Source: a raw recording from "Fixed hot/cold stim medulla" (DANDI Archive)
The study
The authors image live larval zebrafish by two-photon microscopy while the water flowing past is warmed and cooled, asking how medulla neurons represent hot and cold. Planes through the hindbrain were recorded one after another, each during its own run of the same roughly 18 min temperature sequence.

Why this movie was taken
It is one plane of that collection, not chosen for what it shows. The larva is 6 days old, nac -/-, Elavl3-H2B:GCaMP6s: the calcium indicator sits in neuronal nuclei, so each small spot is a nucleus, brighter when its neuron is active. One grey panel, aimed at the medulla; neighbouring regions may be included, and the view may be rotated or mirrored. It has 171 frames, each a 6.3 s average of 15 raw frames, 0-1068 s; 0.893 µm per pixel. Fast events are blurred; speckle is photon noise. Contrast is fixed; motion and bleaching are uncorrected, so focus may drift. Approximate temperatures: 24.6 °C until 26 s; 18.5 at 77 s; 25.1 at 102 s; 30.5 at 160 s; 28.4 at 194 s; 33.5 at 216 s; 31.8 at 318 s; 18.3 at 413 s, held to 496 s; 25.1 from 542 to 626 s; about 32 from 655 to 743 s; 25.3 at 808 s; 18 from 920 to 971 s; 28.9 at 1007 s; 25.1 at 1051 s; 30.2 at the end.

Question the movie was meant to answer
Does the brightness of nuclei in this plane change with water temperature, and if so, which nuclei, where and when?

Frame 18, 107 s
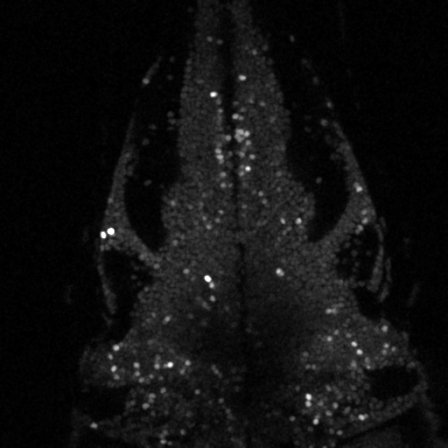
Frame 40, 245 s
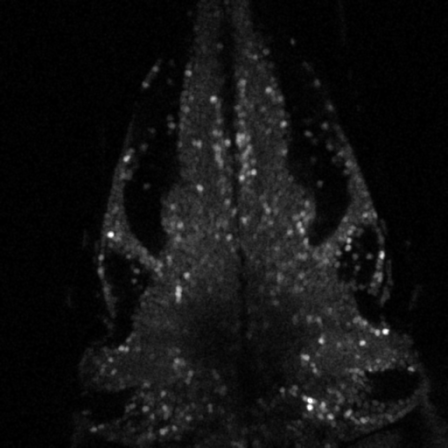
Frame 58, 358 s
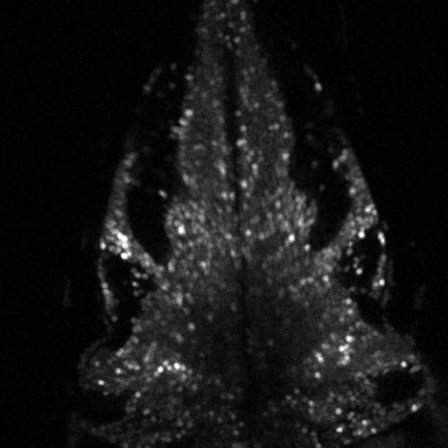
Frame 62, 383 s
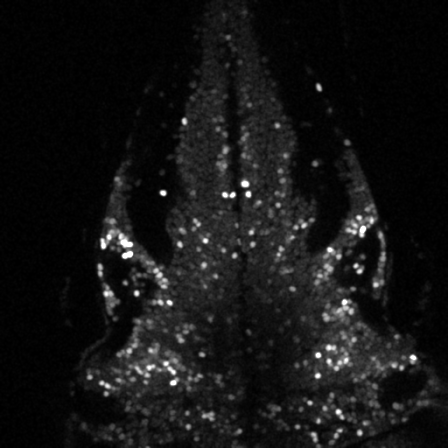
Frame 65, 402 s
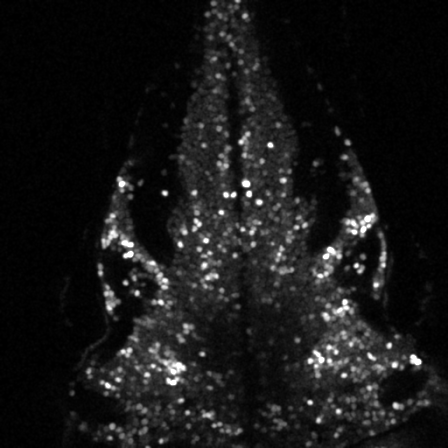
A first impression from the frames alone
A tiny near-mirror-symmetric set of neurons fires on rewarming from cold, not on equal or hotter warmth. Seen: a tight pair lights at one site in all three rewarmings (107-119, 515-547, 999-1005 s). A fainter neuron at about the mirrored position is visible at 107 and 515 s. Controls: the pair is dark at 980 s in a plane like 515 s, dark at 823-854 s (about 25 °C) in a similar plane, dark at 578 s and dark during heating at 151 and 653 s. Inference: an off-cold or rebound channel, perhaps release from cold-driven inhibition, reporting relief from cold rather than temperature. The late unilateral bias could be biological or due to plane tilt.

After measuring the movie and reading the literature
Two neurons prefer rewarming, but not exclusively
In one zebrafish larva, two touching hindbrain neurons were brighter in all three rewarmings from cold water than in any of three heatings from milder water, but they also responded weakly to heat, one site was already lit in the cold once, and the supposed mirror partner does not share the pattern.

Two touching nuclei left of the hindbrain midline are brighter in all three rewarmings from cold than in all three heatings from milder water: 0.97, 0.96, 0.80 against 0.19, 0.21, 0.49 for the upper, and 0.91, 0.88, 0.54 against 0.24, 0.26, 0.34 for the lower (images). Sliding their traces along the schedule matches this in only 5 and 7 of 170 shifts, mostly near true alignment. That is two nuclei in one fish, picked because they looked striking.

The measurement that goes against selectivity is the rise over the level just before each ramp. The upper nucleus rises 0.83, 0.86 and only 0.29 in rewarming, against 0.41 in the third heating, and 39 of 170 shifts do as well. Its site was already on from 936 s, in 18 °C water. The lower nucleus passes narrowly. Both respond to heating at 660 s. So the word 'only' is wrong.

Could the recording have made this? The plane moves with temperature, and no motion was corrected. In frames whose surrounding texture matches, the upper nucleus has medians of 0.73, 0.91 and 0.55 in rewarming and 0.10, 0.08 and 0.13 in heating, so focus alone is unlikely. A stricter match left no heating frame for it, and the 578 s and 823-854 s controls are unmatched. Averaging 6.3 s hides fast events and smears movement; display saturation hides true peak ratios; single-plane imaging lets a neighbour replace a nucleus. Timing and order of the nuclei should not be read.

The mirrored right nucleus lies about 6 pixels from the reflected position but also lights after heating and in cold holds. The pair's site is in none of the five other movies. I looked for a wider class: 10 of 450 nuclei here and 9 of 583 in fish 94 seemed rewarming-only, but once heating 3 was focus-matched only 1 of 9 and 2 of 4 testable cells stayed below half their weakest rewarming peak, many having been on already. The held-out scores of 20/23 and 15/15 are reached by 17% and 9% of shifted schedules. I do not claim a class.

The best reading is an adapting warming response that is larger from a cold start. Heating rate does not explain it. Whether recent cold or temperature range sets it is untested, as are arousal and release from inhibition. The record has no results. The nearest paper opened, mouse lamina I, reports heating responses that depend on adaptation temperature in the opposite direction. What is new is small: a graded preference in two cells of one larva.

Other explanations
1. Intermediate-temperature tuning (about 20-28 °C) with adaptation, about 20%. For: peaks at 21-25 °C twice. Against: partly matched frames 3-5 at 24-25 °C are dim (0.10-0.19), though these precede any cooling to 18 °C; activity lasts to 29 °C in event 3. The 25 °C plateau and 24 °C drift have no matched frames.
2. Cold-driven or mixed nucleus with slow decay, about 12%. For: on at 936-980 s in 18 °C water. Against: 0.10 in matched frames of cold hold 2 just before rewarming.
3. Motor, arousal or flow-switch response, about 13%. For: widespread activity near 119, 666 and 999 s. Against: onset at 101 and 515 s without such an event; widespread events at 220 and 364 s barely recruit the pair. No tail record.
4. Focus bringing permanently bright nuclei into view, about 5%: disfavoured by a check, but focus clearly affects onset, decay and order.

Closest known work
Nearest opened: PMC8374708 (passages), mouse lamina I projection neurons, where heating responses depend on baseline/adaptation temperature. Same: response to warming depends on starting temperature. Differs: mouse spinal cord, noxious heat, and higher baselines give larger responses, the opposite direction. PMC10624821 (opened, passages): fly thermosensory projection neurons include fast-adapting ON/OFF responders; TPN-IIIs respond to heating or cooling largely independent of baseline. PMC6584069 (not opened, abstract): post-inhibitory rebound in auditory brainstem, mechanism analogue only. No zebrafish thermal hindbrain paper was retrieved, so that nearest literature was not tested. Left as new: only a graded preference for warming from cold in two nuclei of one larva.

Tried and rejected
Wider rewarming-only class: not supported after focus matching and schedule shifts. Exclusive rewarming tuning: rejected. Functional mirror partner: rejected. Heating rate alone: rejected by comparable and slower ramps. Permanently bright nuclei entering focus: disfavoured, not perfectly excluded. First max-in-window population search set aside because cold activity carries into rewarming. Rigid registration alone was insufficient because texture changes with temperature. Rostral location was not established.

